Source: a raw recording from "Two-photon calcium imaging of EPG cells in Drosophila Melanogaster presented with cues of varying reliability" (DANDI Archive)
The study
The authors image EPG neurons, the head-direction (compass) cells of the Drosophila central complex, in head-fixed flies walking on an air-supported ball. A bright stripe and/or a wind stream serves as direction cue. The study asks how cue reliability shapes the head-direction signal and how cues are combined and learned.

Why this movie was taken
It is one of many recordings, not chosen for what it shows, and may be uneventful. Adult female fly 37 (60D05/GCaMP7f), in an initial block labelled wind alone, closed loop (the cue moves with the fly's own turns). Two-photon imaging of the protocerebral bridge, which runs across the frame; each half maps the full circle of directions. GCaMP7f brightens with calcium, a proxy for activity. Top: fluorescence. Bottom: same view, rise above each pixel's 20th percentile in this clip; leftover brain movement also shows there. Each frame averages 12 planes and 2 volumes, about 0.22 s apart, 0 to 29.85 s (times from the stated volume rate). Rigid in-plane motion correction, smoothing, fixed contrast; rotated, possibly mirrored. No scale. Behaviour cannot be aligned to these images, so heading, turning and wind direction are unknown.

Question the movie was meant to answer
Where along the bridge is EPG calcium activity raised during this block, and does its position or strength change over time?

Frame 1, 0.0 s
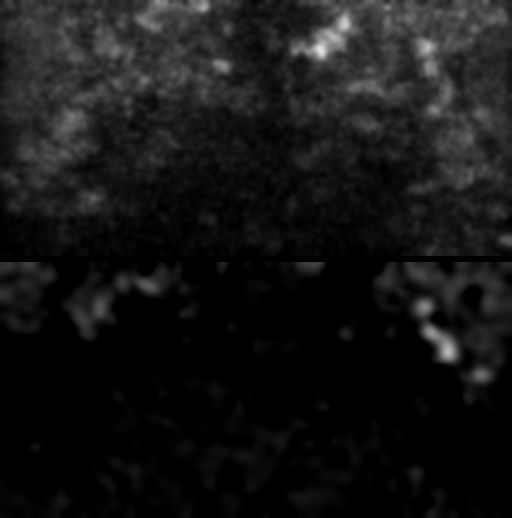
EPG neurons carry the fly's compass signal. From other work, each receives input in one wedge of the ellipsoid body and sends an axon to one glomerulus of the protocerebral bridge. Recurrent excitation, partly through other central-complex cells, and broad inhibition normally confine activity to one bump in the ellipsoid body, which appears in the bridge as two, one per half [PMC5440168]. Turning signals shift the bump, while sensory inputs, including wind carried from the antennae through ring neurons, anchor it. This block probes how well wind alone supports that signal.

At this moment EPG terminals show no calcium rise that can be placed in the bridge. The bridge is faintly visible as a thin arc, and the only clear rises, a short run far from the midline in one half and a weaker broken patch in the other, lie outside that arc. They are probably other labelled processes or tissue out of its usual position, not a compass bump. Bridge glomeruli are mostly dimmer than their own baseline, so the first volume may be out of focus or still settling, and this cannot be read as EPG silence. The brightest raw patch, beside the midline, also lies outside the arc and shows no rise; it is probably cell bodies or strongly labelled processes.

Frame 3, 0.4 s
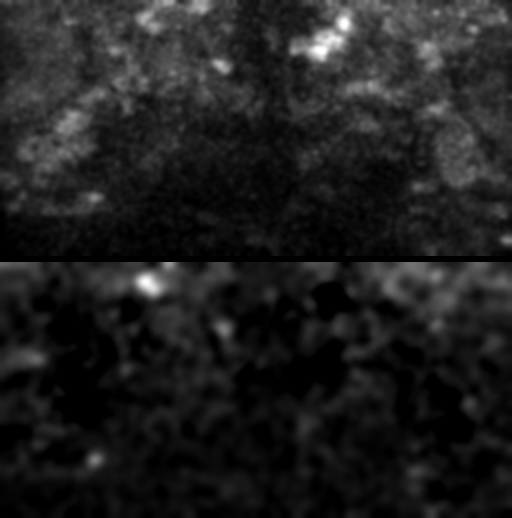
EPG terminals still show no compass bump. The run of raised signal outside the bridge in one half is lost by 0.2 s. In other work jGCaMP7f takes about 0.28 s to lose half its signal in vivo [PMC10060165], so complete loss in one sample is suspicious, and the whole field brightens by nearly a fifth from 0 to 0.4 s, in the bridge and outside it. The brain probably shifted in depth, or the first volumes were still settling.

The opposite half now has a compact rise that holds through 0.4 s, with a weaker spot nearer the midline. Both lie outside the arc of the bridge, so they may be EPG cell bodies or other labelled processes rather than terminals. The outer ends and midline-side glomeruli of the bridge remain slightly below their own baselines. The bright midline-side patch also brightens without clearly passing its baseline, so its behaviour here says nothing about EPG firing.

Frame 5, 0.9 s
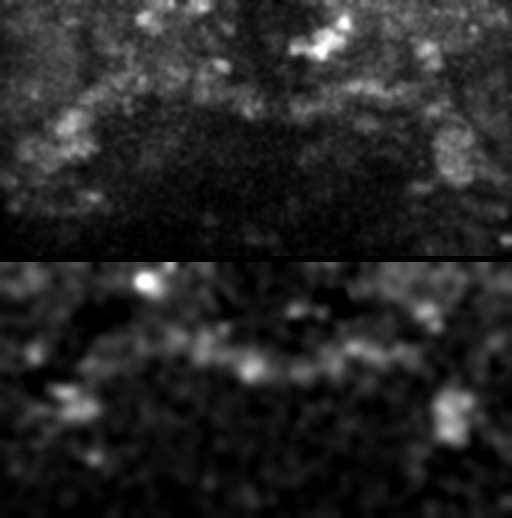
EPG terminals now show a calcium rise along much of the bridge in both halves. A faint increase appears at the outer ends and beside the midline by 0.7 s, then by 0.9 s a beaded arc follows the bridge across the midline. The strongest rises are at both outer ends and just beside the midline in one half, with a weaker, broad stretch in the other. Because each half repeats the circle of headings, outermost and innermost glomeruli represent neighbouring directions, so this may be one bump straddling the map's wrap-around. The raised stretches between could instead mean a general increase in EPG drive, or the bridge shifting into the imaged depth. The field as a whole is still brightening slightly and one end of the bright midline-side patch rises too, so movement remains possible, but the whole field gains only about 6% while the strongest glomeruli rise by a third to three quarters above baseline.

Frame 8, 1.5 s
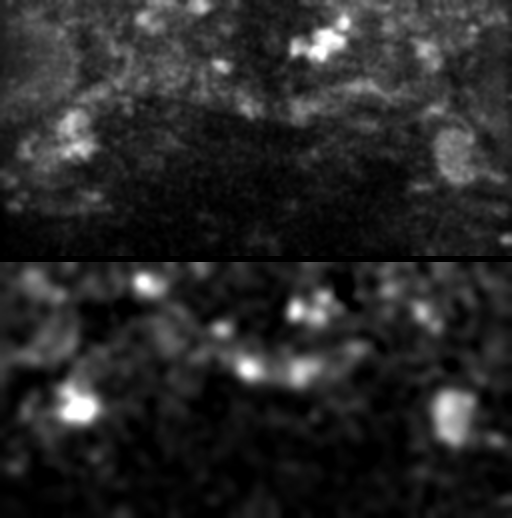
EPG activity is narrowing to the two ends of each half-bridge. From 0.9 to 1.5 s, calcium falls in the glomeruli between while it rises at one outer end and stays high at the other. Beside the midline, one inner patch strengthens first and its counterpart in the other half brightens by 1.5 s, making a roughly mirror-paired pattern. This strengthens the wrap-around reading: two raised ends per half probably belong to one bump, not two competing headings. Activity concentrates in place, without travelling through successive glomeruli.

Recurrent excitation plus broad inhibition could sharpen a bump this way, and a fade spread over about half a second suits GCaMP7f. A uniform increase in EPG drive now fits poorly. The bright patch outside the bridge keeps rising too, but this need not mean movement: in another block from the same fly, patches outside the bridge brighten and dim with particular glomeruli, as EPG cell bodies would. A depth shift could still contribute. Whether wind holds the bump here cannot be told.

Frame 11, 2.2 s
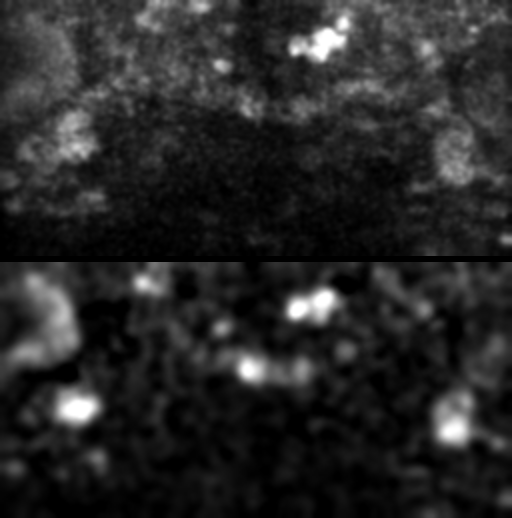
The EPG bump probably holds its place across the map's wrap-around while its flanks narrow. Activity remains concentrated at the outer ends and beside the midline, and the weak rise between them largely disappears by 2.2 s. In one half, calcium concentrates in the farther part of the outer end as the nearer part and the inner patch fade. In the other, the inner patch stays strong and the outer end keeps its core but loses its nearer margin.

In other work, turning moves both bridge peaks the same way along the bridge, so outer activity should shift outward in one half and inward in the other. Trimming of both inner margins therefore fits sharpening better than rotation, although a shift smaller than one glomerulus remains possible.

Tissue movement is a concern, because the edge of a large rounded structure outside the bridge brightens steadily, and a depth shift could account for some of this apparent sharpening. The bright patch near the midline also keeps rising, but that may be calcium in EPG cell bodies and is weaker evidence for movement.

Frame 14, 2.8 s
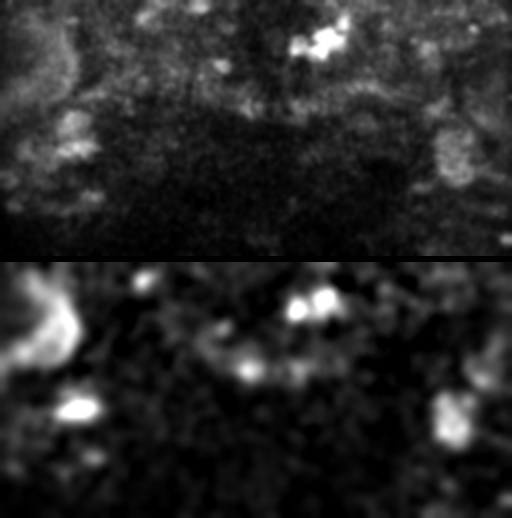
The EPG bump holds its place at the map's wrap-around, with no sign of travel through neighbouring glomeruli. One outer end stays strongly raised throughout, while the inner patch in the same half weakens modestly by 2.8 s. Turning could move activity from inner to outer glomeruli in that half, but should then favour the inner end of the other half. The other inner patch brightens only briefly, at 2.6 s, and its outer end remains raised, so a coherent rotation is not supported.

That second outer end contracts to a small core by 2.6 s, then regains its nearer part at 2.8 s. The sharpening noted at 2.2 s therefore did not last in that half. EPG calcium can rise within one sample, but structures beside both outer ends, including the large rounded one, brighten at the same step, so a small depth shift is at least as likely. The persistent location is more trustworthy than these changes in width.

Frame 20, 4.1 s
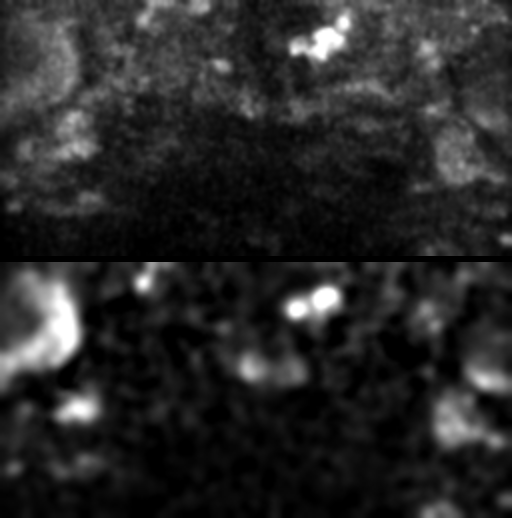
The EPG bump keeps its place at the map's wrap-around for another 1.3 s but probably weakens there. The outer end that had stayed strongest dims unevenly by 4.1 s, and the inner patch in its half also fades, while the faint flank beyond that patch is lost. In the other half, the outer end flickers, dipping at 3.1 s and recovering its core by 3.3 and 3.9 s, then ends dimmer. Its inner patch weakens and partly recovers. No neighbouring glomeruli take over the activity, so this looks like a small loss of strength rather than a rotation.

Weaker EPG drive could lower the peak without moving it; in other work, bump strength falls when a fly turns or walks less, which cannot be checked here. A depth shift remains a rival: the rounded structure stays bright, and processes beside the second outer end become clearer as the bridge dims. Stable position does not show that wind anchors the bump.

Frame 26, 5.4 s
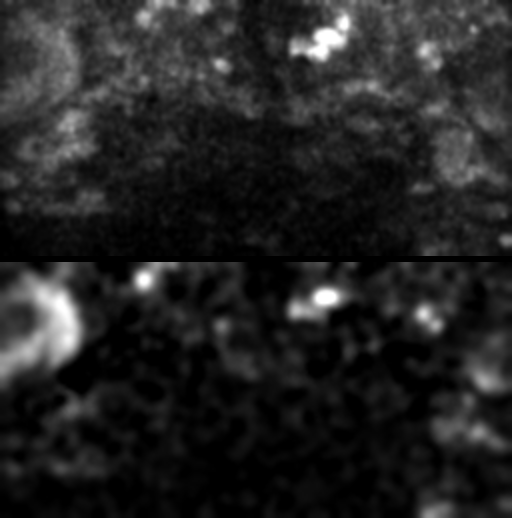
The EPG bump is now fading in place, more completely than at 4.1 s. Calcium at its four sites holds unevenly until 4.8 s, though the outer end away from the large rounded structure is already shrinking. From 4.8 to 5.4 s the core of the other, once strongest, outer end and both inner patches fade steeply, to about a fifth of their peaks, while patchy signal lasts a little longer at the first. Three of the four sites pass half of their peak within about 0.2 s of one another, near 5 s, after an earlier fall at the fourth. This shared timing supports the view that they belong to one bump, and the fade suits GCaMP7f after spiking drops.

No other glomeruli brighten, so the bump neither rotates nor jumps to a new heading; EPG drive has probably fallen, for reasons unknown here. The middle of each half-bridge keeps its raw brightness and the large rounded structure dims only slightly, so wholesale loss of focus is unlikely. The bright patch near the midline falls with the bump, as EPG cell bodies would. A slight depth shift may still contribute, and weaker activity could persist.

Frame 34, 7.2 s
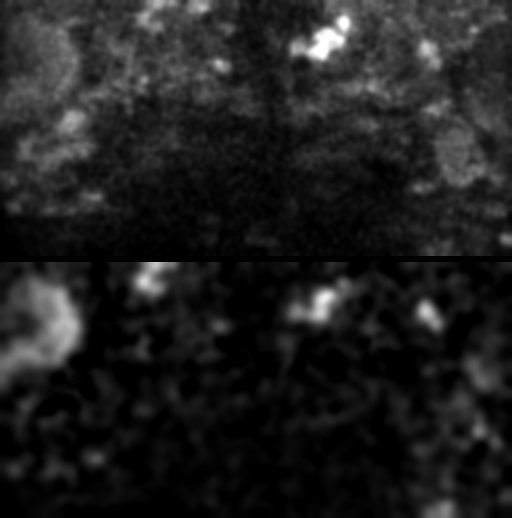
EPG activity finishes its fade at the wrap-around in these 1.8 s, with no new bump forming elsewhere in the bridge. The inner patch beside the midline stays faint until about 6.3 s and is then lost. The outer end beside the large rounded structure lingers longest, flickering from sample to sample up to 7.0 s and dropping to baseline by 7.2 s, too fast to be a convincing GCaMP7f decay; part of the flicker is probably noise or small tissue movements. The opposite outer end is weaker throughout. The remaining pattern still has its peak at matching places in the two halves, so it is more likely the tail of the bump than unrelated residue.

The large rounded structure now dims gradually while the bridge falls. If a depth shift alone had traded one for the other, the bridge should be recovering, so a real fall in EPG drive becomes somewhat more likely. Near-baseline signal does not mean silent neurons: each pixel is compared only with its own low values, so a weak compass bump could persist unseen.

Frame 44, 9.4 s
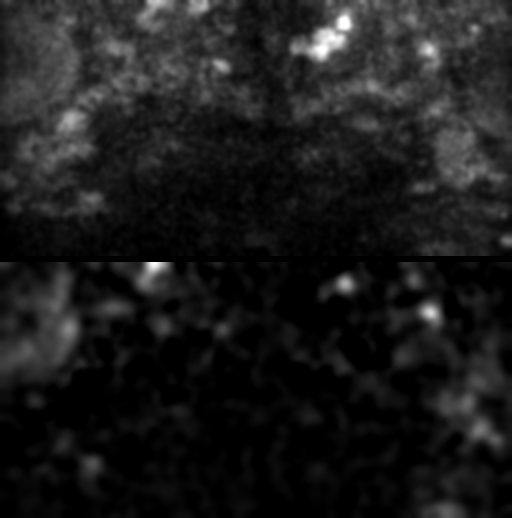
EPG activity stays near its low baseline for another 2.2 s, with no visible paired bump re-forming. The brightest candidate, strengthening at 8.7 s near the outer end away from the large rounded structure, lies mostly in processes just beside that end, which have stayed bright since about 3 s; the bridge tip itself averages no rise. It is therefore not evidence that the bump has returned to the wrap-around.

The small differences that remain among glomeruli do match between the two halves more often than chance, favouring the middle of each half rather than the wrap-around. A weak bump may thus persist and have moved on, although the signal is far too faint to follow by eye and a change in baseline could displace its apparent peak.

The large rounded structure keeps dimming, and the bright patch near the midline loses most of its rise, leaving a small spot at one edge. The imaged depth may still be drifting. Yet bridge neuropil remains visible in raw fluorescence in both halves, which favours low EPG drive over loss of the bridge from view.

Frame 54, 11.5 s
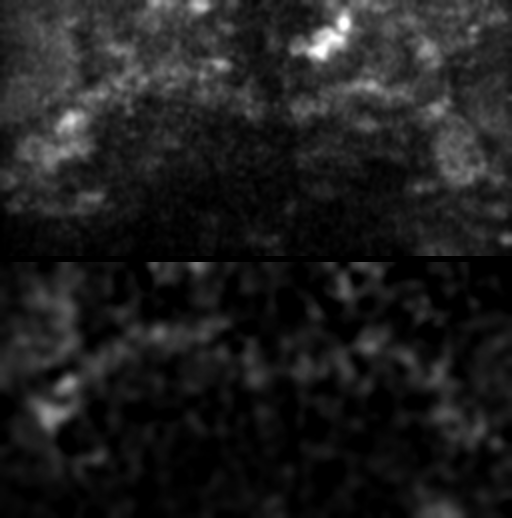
Calcium rises in two small patches near the outer end of the bridge beside the large rounded structure. A weak rise appears there at 10.0 to 10.5 s, holds in both patches through 10.9 and 11.1 s, and is strongest at 11.5 s, so it outlasts sample-to-sample flicker. The patches lie on either side of the place where the bump's outer end stood in the first 5 s, which itself stays near baseline. The farther patch sits beyond the visible bridge tip, so it could be the last glomerulus or another labelled process, and this is not simply the earlier bump returning. At 11.5 s a faint rise also follows the rest of that half, with weaker, broken patches along the other.

Renewed EPG drive is plausible, and the sequence resembles the one around 0.9 s, but the broad arc rests on one sample and no clear bump stands out from it. The bridge brightens as the rounded structure and several spots outside it dim, which a returning focal depth could produce. This weakens the 7.2 s argument against a depth shift.

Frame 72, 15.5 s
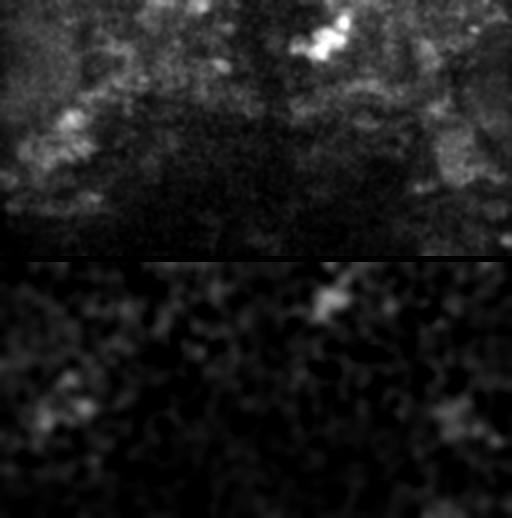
EPG terminals do not build the broad rise of 11.5 s into a strong compass bump. The arc has largely gone by 12.2 s and only a diffuse trace returns in one half at 12.9 s. What lasts is a weak rise near the outer end beside the large rounded structure: its farther patch stays raised throughout, while the nearer parts come and go, clearest around 13.3 to 14.2 s. It outlives the fading of that structure's rim after 12.2 s, so modest local activity is plausible, though the farther patch may not belong to the bridge.

The opposite outer end rises weakly at 14.2 s, drops at 14.8 s and returns at 15.5 s, and each inner patch rises briefly, one around 13.5 s and the other around 15 s. From about 13.7 to 14.6 s the two halves agree on a faint peak at the wrap-around, then disagree by 15.5 s. A weak bump may have returned there, but it is not held. The bright patch near the midline, outside the bridge, rises and falls at the same samples as the opposite outer end, so small brain movements may explain some of this apparent pairing. No clear rotation is visible.

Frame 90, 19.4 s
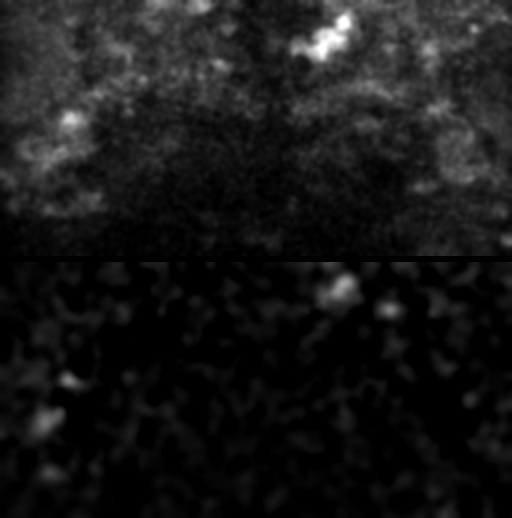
EPG activity is probably present weakly at the wrap-around for about two seconds. From 16.8 to 18.7 s both inner patches and the core of the outer end beside the large rounded structure are slightly raised, while the opposite outer end stays at baseline. In other work, the partner of this outer end is the inner end of the opposite half, so the pattern fits one faint bump, shifted slightly outward in one half and inward in the other compared with the first 5 s. The two halves agree on this position in nearly every part of the stretch, which a depth shift would not easily arrange.

The strongest local rise is in the farther patch beyond that outer end, which climbs to a peak near 18.3 s and about halves by 19.2 s. It may be the last glomerulus of the same bump or a neighbouring labelled process. At 19.4 s the core between the farther patch and a small nearer spot has dropped out, leaving them separate, and the inner patches have returned to baseline.

Tissue movement remains a rival: the midline-side patch changes unevenly, and small spots outside the bridge brighten late.

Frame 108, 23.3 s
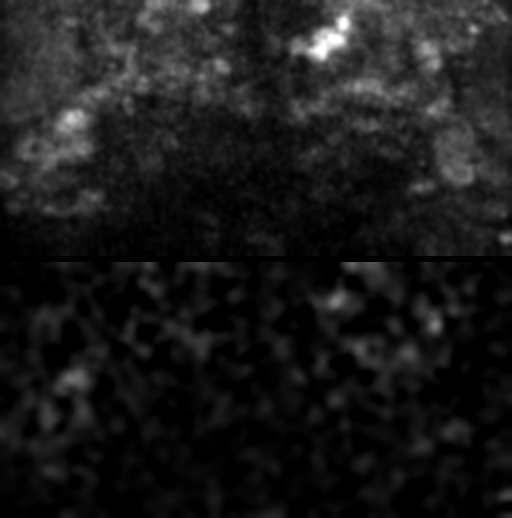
The farther patch beyond the outer end beside the large rounded structure keeps a compact calcium rise from 20.0 to 22.0 s, so the weakening noted at 19.4 s did not last. The opposite inner end, the outer end's expected partner, rises only briefly at 20.5 s and is at baseline afterwards while the patch stays strong. That mismatch weakens the case that the patch reports the compass bump.

At 22.7 s the pattern changes: the rise spreads inward through the outer end and along the adjoining bridge, while weak patches appear in the inner and middle parts of the other half. By 23.3 s the outer end is only faintly raised, mainly in its nearer part, and the other half keeps faint signal around its middle. Around 22.4 to 23.1 s the weak peaks stand at matching glomeruli in the two halves, and both edge the same way along the bridge, inward in one half and outward in the other, by less than a glomerulus. A faint bump moving with a turn would do this, but the movement is too small and weak to establish.

A short increase in EPG drive is also possible. So is brain movement, because spots outside the bridge also change.

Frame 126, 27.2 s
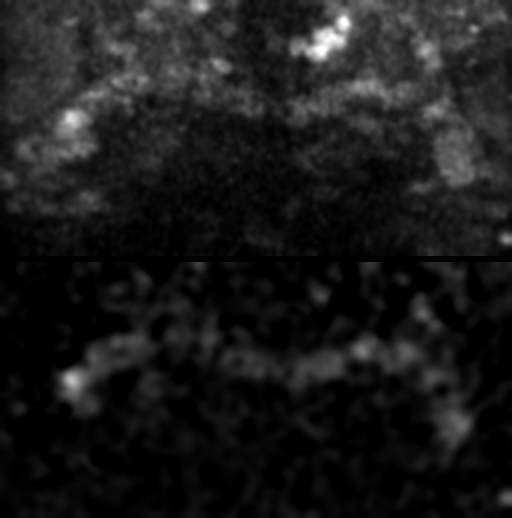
EPG terminals regain calcium along most of both half-bridges by 27.2 s, and a weak bump probably rotates as they do. From 24.2 to 25.5 s, activity rises in the nearer part of the outer end beside the large rounded structure and inward from it, while the middle of the other half brightens. It fades by 25.9 s except at that outer end. At 26.4 s a stretch from that end to the middle of its half lights up with glomeruli just beyond the middle of the other half. At 26.6 s the stronger activity has moved to the inner part of the first half and the outer part of the second, and at 27.0 s it stands at the inner and outer ends. Both halves thus shift the same way along the bridge by about three glomeruli in 0.6 s, as a fast turn would produce and a depth shift would not easily mimic.

The arc is visible at 27.0 s and fuller at 27.2 s. GCaMP7f fading slowly behind a moving bump could leave such a trail; a broad increase in EPG drive is the alternative. The farther patch of earlier stays dark, which supports its lying outside the bridge. Focus drift may still add to the arc, since the raw outline of the bridge also becomes clearer.

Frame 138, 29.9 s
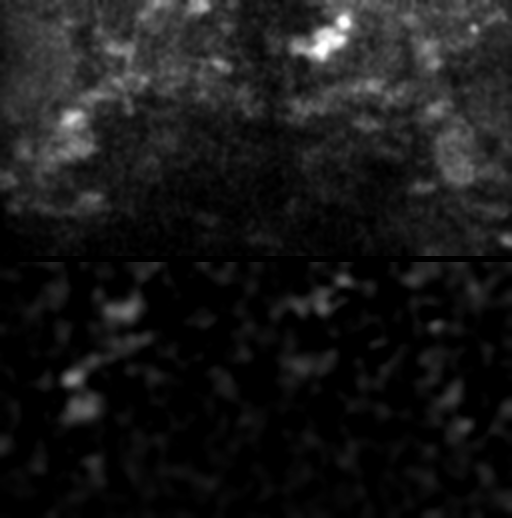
EPG terminals lose the broad calcium rise without sharpening it into a clear bump. The arc peaks at 27.5 s, when the outermost glomeruli beside the large rounded structure join it and the inner part of the other half becomes strong, the next step past the wrap-around. It holds to 27.9 s, mostly drops out at 28.1 s, returns more weakly at 28.5 s, breaks up by 29.0 s and is nearly gone at 29.4 s. At 28.5 to 28.8 s that outer end and its partner, the opposite inner end, stay higher than the other two ends, so a weak bump may remain there. Falling EPG drive could explain the overall fade, but not easily the brief dropout and return. The midline-side patch rises from 28.1 s as the bridge weakens, so a depth shift may contribute.

By 29.9 s the outer end beside the rounded structure is raised again, with its partner only faint. Spots outside the bridge also rise.

Across the clip, the best-supported bump sits at the wrap-around from about 1.5 to 5 s, then fades in place. Later activity is much weaker, but its position usually matches between the halves, and it probably rotates around 26.4 to 27.5 s. Wind's role remains unknown.

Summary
EPG neurons hold a heading estimate as one bump of activity, which in other work appears in the bridge as two, one per half [PMC5440168]. Recurrent excitation and broad inhibition shape it, turning signals shift it, and cues such as wind can anchor it. Early samples (0 to 0.4 s) show no bridge bump and are unreliable, because the whole field was still brightening. EPG calcium rises along much of the bridge at 0.7 to 0.9 s, and by 1.5 s concentrates at both outer ends and beside the midline. Outer and inner glomeruli encode neighbouring directions, so these four sites probably form one bump at the map's wrap-around. It stays there, weakens by 4.1 s, passes half its peak by about 5 s and is gone by 7.2 s. Later activity is much weaker, yet its faint peaks usually stand at matching places in the two halves, so a weak bump probably persists. The most obvious later signal, a patch beyond one outer end, may not be bridge at all. Around 26.4 to 27.5 s activity shifts the same way in both halves and swells into a broad arc, which then fades unsteadily. Depth shifts may contribute throughout.

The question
The movie answers this partly. EPG calcium is most clearly raised at the outer ends and beside the midline from about 1.5 to 5 s; 2.2 s shows all four sites, and 7.2 s shows their loss. In that stretch strength changes while position does not. Afterwards position probably does change, but at low strength: a faint peak near the middle of each half around 9 s, back near the wrap-around at 16.8 to 18.7 s, matching glomeruli again at 22.7 s, and same-way movement through 26.4, 26.6 and 27.0 s into the arc of 27.0 to 27.9 s. A change of imaged depth should alter the halves in mirror fashion, and this pattern does not. Glomerular borders are unresolved, single samples are noisy, and the percentile baseline hides steady activity. Without behaviour, neither the turns nor wind's role can be judged.

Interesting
1. The bump fades without moving (1.5 to 7.2 s). The network may lose drive while keeping its heading estimate, perhaps because the fly stopped. A bright patch outside the bridge fades with it, as EPG cell bodies would, while the large rounded structure follows a slower course. I have moderate confidence in the fade, and little in its cause. Aligned walking data and a calcium-independent red marker would separate behaviour from depth shifts.

2. A weak bump seems to outlast the visible one and to rotate by about three glomeruli in 0.6 s near 26.6 s, leaving a broad arc. The slow indicator trailing a fast turn would explain the arc; a surge of EPG drive is the alternative. Confidence is moderate that the halves move together, and low for what the arc means. Aligned heading, or faster single-plane imaging with a faster indicator, would decide.

3. A patch just beyond one outer end stays bright from about 10 to 22 s. It is raised with its expected partner at 16.8 to 18.7 s but not at 21 to 22 s, and it takes no part in the broad arcs. It may be the last glomerulus or a neighbouring labelled process. Resolving the planes separately, or imaging the ellipsoid body and bridge together, would show which.

